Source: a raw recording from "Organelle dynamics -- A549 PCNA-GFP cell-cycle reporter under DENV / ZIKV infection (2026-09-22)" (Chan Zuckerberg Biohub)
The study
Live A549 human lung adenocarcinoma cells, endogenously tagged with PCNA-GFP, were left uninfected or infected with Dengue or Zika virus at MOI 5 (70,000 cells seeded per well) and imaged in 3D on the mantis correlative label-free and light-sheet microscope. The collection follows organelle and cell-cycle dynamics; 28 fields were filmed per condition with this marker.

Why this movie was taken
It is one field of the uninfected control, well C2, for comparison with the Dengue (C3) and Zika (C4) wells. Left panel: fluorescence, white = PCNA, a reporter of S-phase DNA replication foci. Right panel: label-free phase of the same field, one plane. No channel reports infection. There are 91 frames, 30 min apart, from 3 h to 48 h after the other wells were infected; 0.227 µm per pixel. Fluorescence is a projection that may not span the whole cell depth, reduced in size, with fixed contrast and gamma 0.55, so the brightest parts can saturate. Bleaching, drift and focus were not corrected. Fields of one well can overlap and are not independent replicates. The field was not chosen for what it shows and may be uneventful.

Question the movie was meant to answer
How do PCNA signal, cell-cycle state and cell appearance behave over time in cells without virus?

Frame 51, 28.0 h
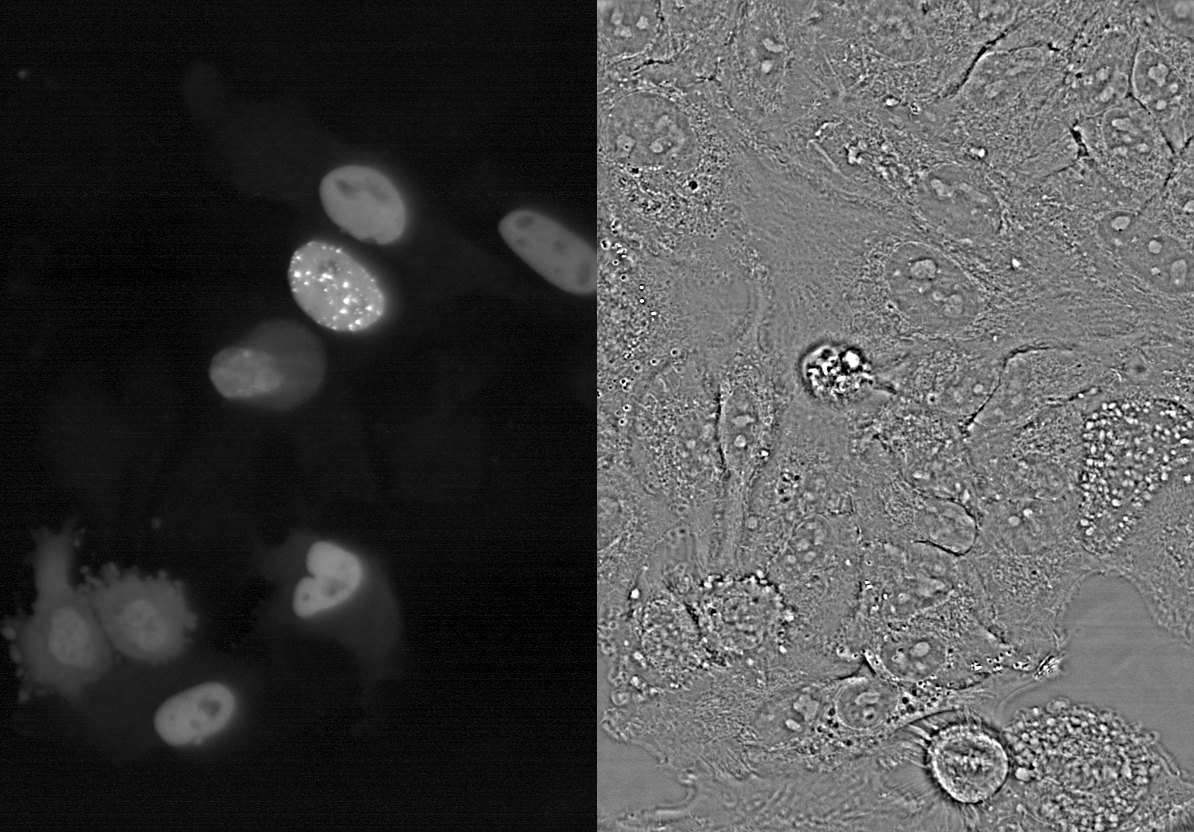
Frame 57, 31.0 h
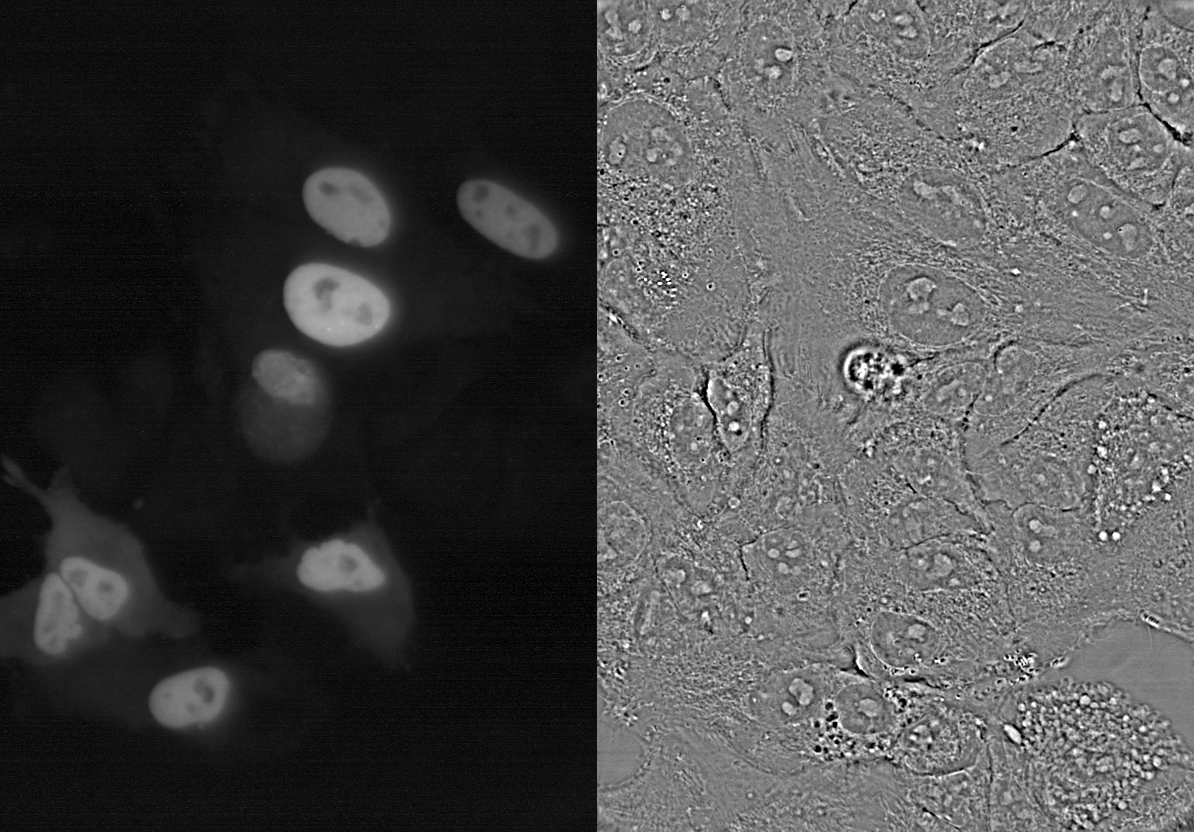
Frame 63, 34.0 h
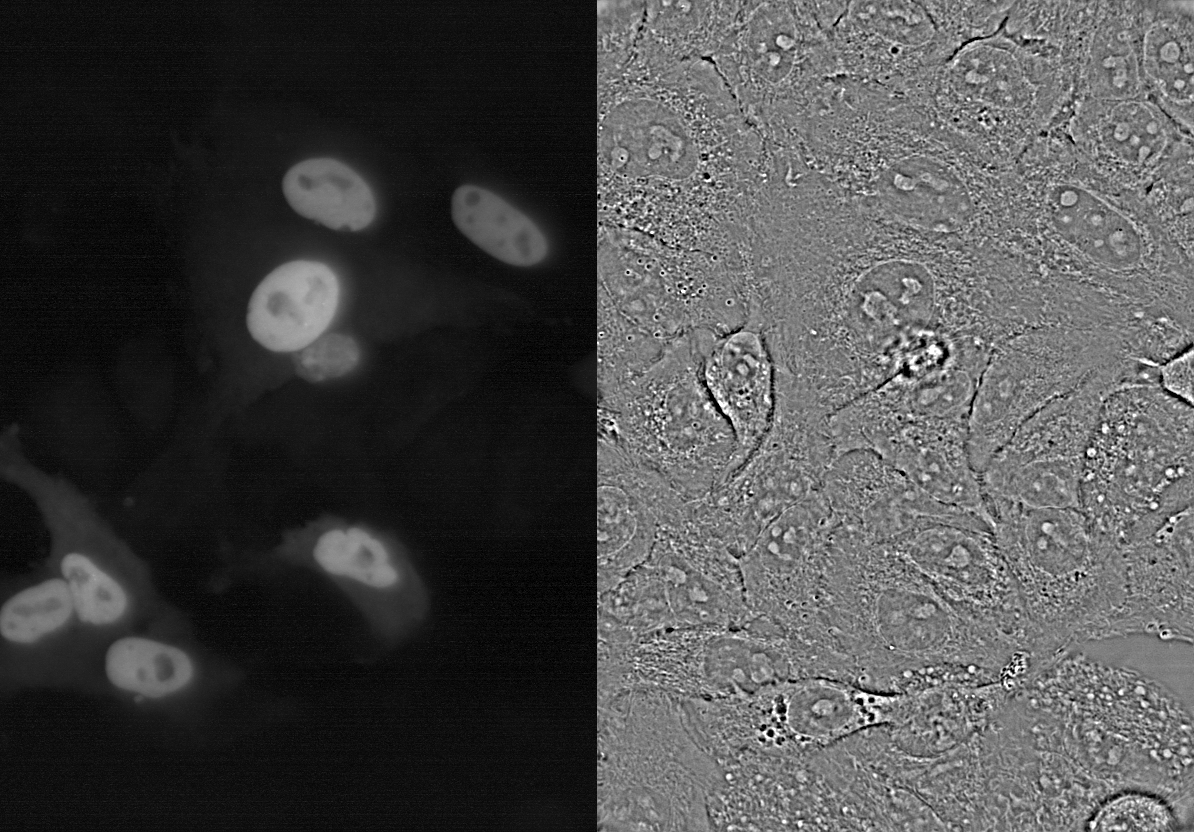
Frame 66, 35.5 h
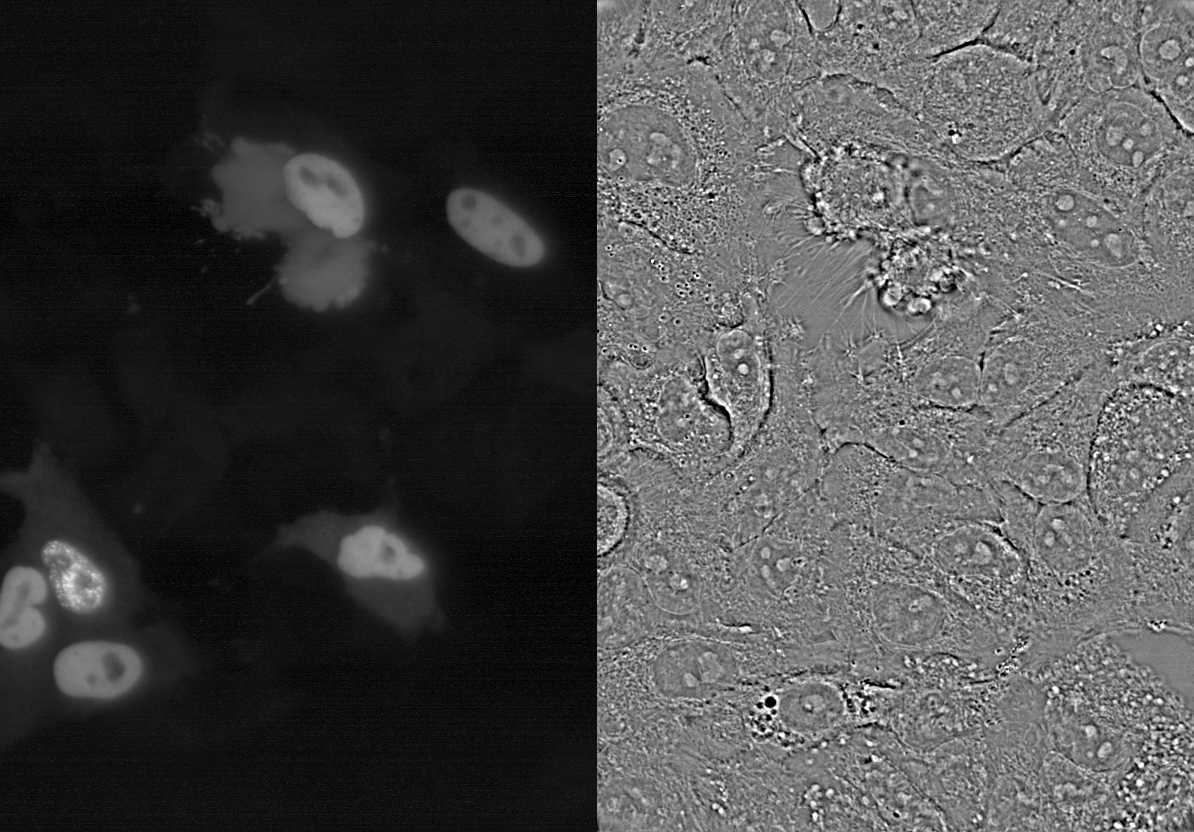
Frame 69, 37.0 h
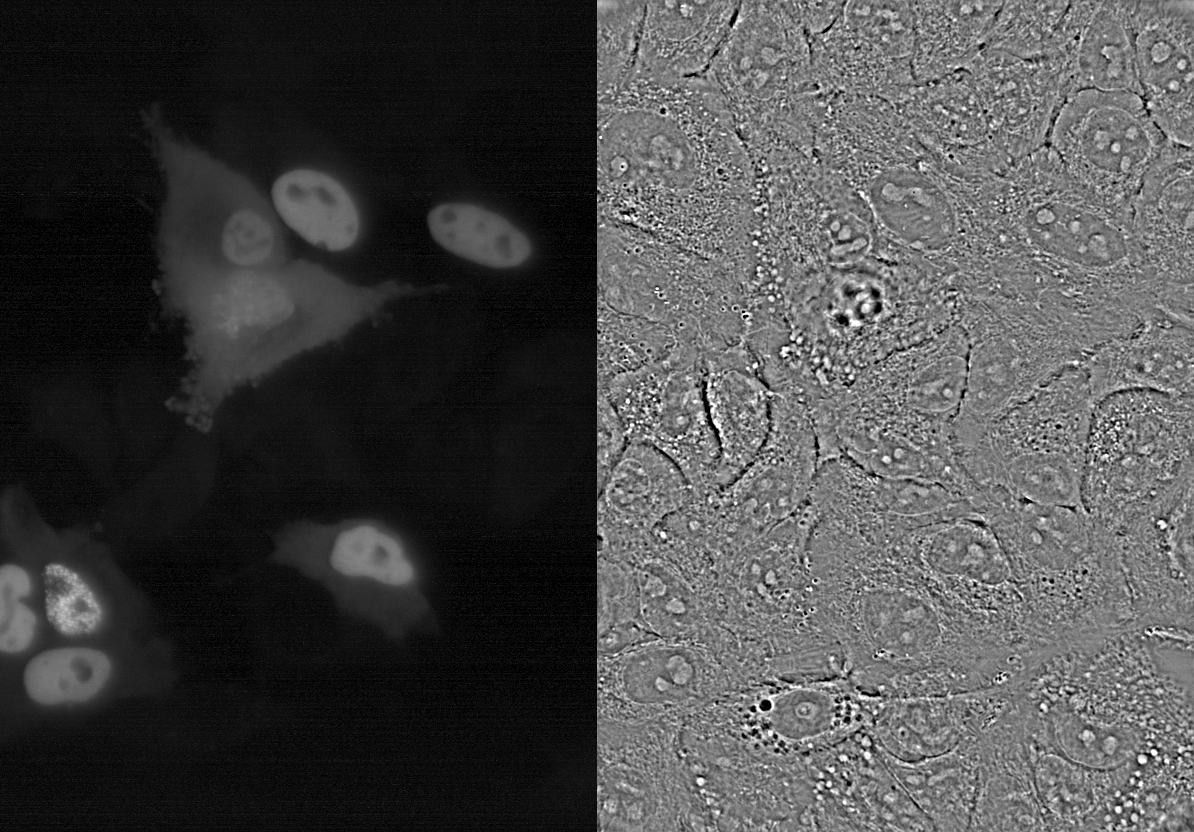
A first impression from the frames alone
The dying cell sits against one G2 nucleus through that cell's unusually long G2, then appears inside or on its daughters. Frames: the upper-left cell smooths its PCNA at 28.5 h and divides by 35.5 h, a G2 of about 6.5 h against 3-4 h in three other cells. From about 30 h the dying remnant lies beside its nucleus, and at 33.5-35 h it is pressed against it. After division a vacuolated, PCNA-containing body lies next to the lower daughter's nucleus. Inference: the mother, not a daughter, may have begun engulfing the corpse during G2 and carried it through mitosis, and the load or contact may have delayed entry. The alternative is passive overlap plus ordinary G2 variation; this is one cell.

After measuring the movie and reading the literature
Corpse touches slow-dividing cell, joins daughters after division
One uninfected lung cancer cell waited unusually long between copying its DNA and dividing, but a dead cell touched it only in the second half of that wait, and another cell waited as long without one, so this movie does not show that the corpse caused the delay or was carried through division.

Tests that would decide this could not be run: z-sections, a membrane marker, and G2 lengths of many cells touching corpses. What follows rests on one corpse-contacting cell.

The tagged mother finishes DNA replication at 28.5 h, when its PCNA foci vanish, and enters mitosis at 35.0 h, when PCNA spills into the cytoplasm. Its 6.5 h G2 is genuinely long. Among 47 other divisions in five uninfected fields of this well the median is 2.5 h, and 1 of 47 reaches 6.5 h (rank p 0.04). That speaks against dismissing the coincidence. But that one cell, in field_C_2_0178, spends 7.0 h in G2 with no corpse touching it, so a long G2 can arise without one. The other comparators were not screened for corpses, and fields of one well are not independent.

The dying cell does not sit against the nucleus through G2. At the start it is about 11 um away; it reaches the nucleus at 31.0 h and stays for the last 4 h, although its faint bleb comes near earlier. By first contact about half of the comparison cells would have divided. A slow cell is exposed longer to a wandering corpse, so the association is biased (inference).

Did the mother carry the corpse through mitosis? At 35.0 h PCNA outlines the whole cell, and the corpse straddles her lower edge: 72-87 grey levels on her side, 22-31 on the outer side. Phase shows the cell border running into the body. In projection it is not broadly embedded. My ring lies outside the body, however, and would miss a thin wrapped rim, so partial or even full uptake is less likely but not excluded.

One hour later, after division, the body has moved 11-17 um, depending on how its centre is measured, and has cytoplasmic or nuclear signal on every side. It breaks into granules between the daughter nuclei and persists to 48 h. Uptake by a daughter or simple overlap both fit; the projection alone could produce apparent contact before division and apparent enclosure after it. It could not produce the G2 timing, which depends on nuclear texture.

The daughters separate, and a border is visible at frame 84, though unclear in other late frames.

The nearest paper opened, PMC6076230, reports engulfed live cells disturbing host division, not G2. PMC9816111 reports lengthened mitosis with inner cells. I found no abstract on G2 delay by a corpse; this movie does not supply one. The record has no paper.

Verdict: long G2 seen, contact seen but late; cause and carriage untested here and not supported.

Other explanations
1. Partial engulfment by the mother from about 33 h, completed at or after division, no effect on G2 (about 20%). For: apposition for 4 h; joint movement. Against: background signal on the outer side, which does not exclude a thin cup.
2. Full engulfment in G2 and carriage through mitosis (about 10%). For: a bulging corpse at the cell edge with a thin rim would look similar. Against: cell edge runs into the body and outer side dark.
3. Contact or load delayed mitotic entry (about 5-10%; could combine with 1 or 2). For: rank p 0.04. Against: late contact, a 7.0 h cell without contact, n = 1.
4. The body only lies above, below or between the daughters (about 40%; compatible with the best explanation). For: projection, no membrane marker, granules between both nuclei. Against: signal on every side at 67-68 and break-up beside the nuclei over 12 h, neither decisive.
5. Cytokinesis failure: unlikely; daughters separate at 66-67 and a boundary is visible at frame 84, though it is hard to see at 70-82 and 86-91.

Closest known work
Nearest opened: PMC6076230: engulfed live cells physically interfere with host division in p53-mutant cells, giving failed division and tripolar mitosis; engulfment not evident in A549. Same: a cell body associated with a dividing tumour cell. Differs: live engulfed cells and mitotic failure; here a dying cell and a division that completes. Left as new: only one cell's coincidence of a long G2 with late corpse contact, cause untested.
PMC9816111 (opened): cell-in-cell structures persist through mitosis in Pals1-mutant mouse progenitors; mitosis lengthened (67 vs 52 min). Differs: membranes shown; delay in M, not G2.
PMC5505699 (opened): mitosis-driven entosis in adherent epithelium; there the inner cell is the mitotic one.
PMC5464964 (opened): endogenous PCNA reporter; basis of the S/G2 and mitosis criteria.
PMC3485219 (abstract only): apoptotic-cell uptake by a non-professional phagocytic line.
PMC4936369 (abstract only): Salmonella clusters block host cytokinesis.
Searches 20-22 and 34 returned no abstract on G2 delay by a corpse; not proof of absence.

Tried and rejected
Tests that could not be run: z-sections and membrane or lysosome markers (not in these files); G2 in many corpse-contacting cells (only 1 found). Not run for lack of calls: radial profile of the corpse rim at 64 versus 65, where a wrapped rim of mother cytoplasm should brighten as PCNA floods out; corpse screening of all 47 comparators.
Contact throughout G2: rejected by gap measurement. Full carriage: made less likely, not excluded. Corpse-induced cytokinesis failure (my own lead): not supported. Slow S phase as a sign of a slow cell: mother about 15 h, within a broad automatic range in other fields that includes fragments; uninformative, and it gives no independent support for a generally slow cell. Phase-edge contours too noisy. Automatic G2 values were not used unchecked: tracks broke at mitosis, and one S-end call was false (field_C_2_0090 frame 82).

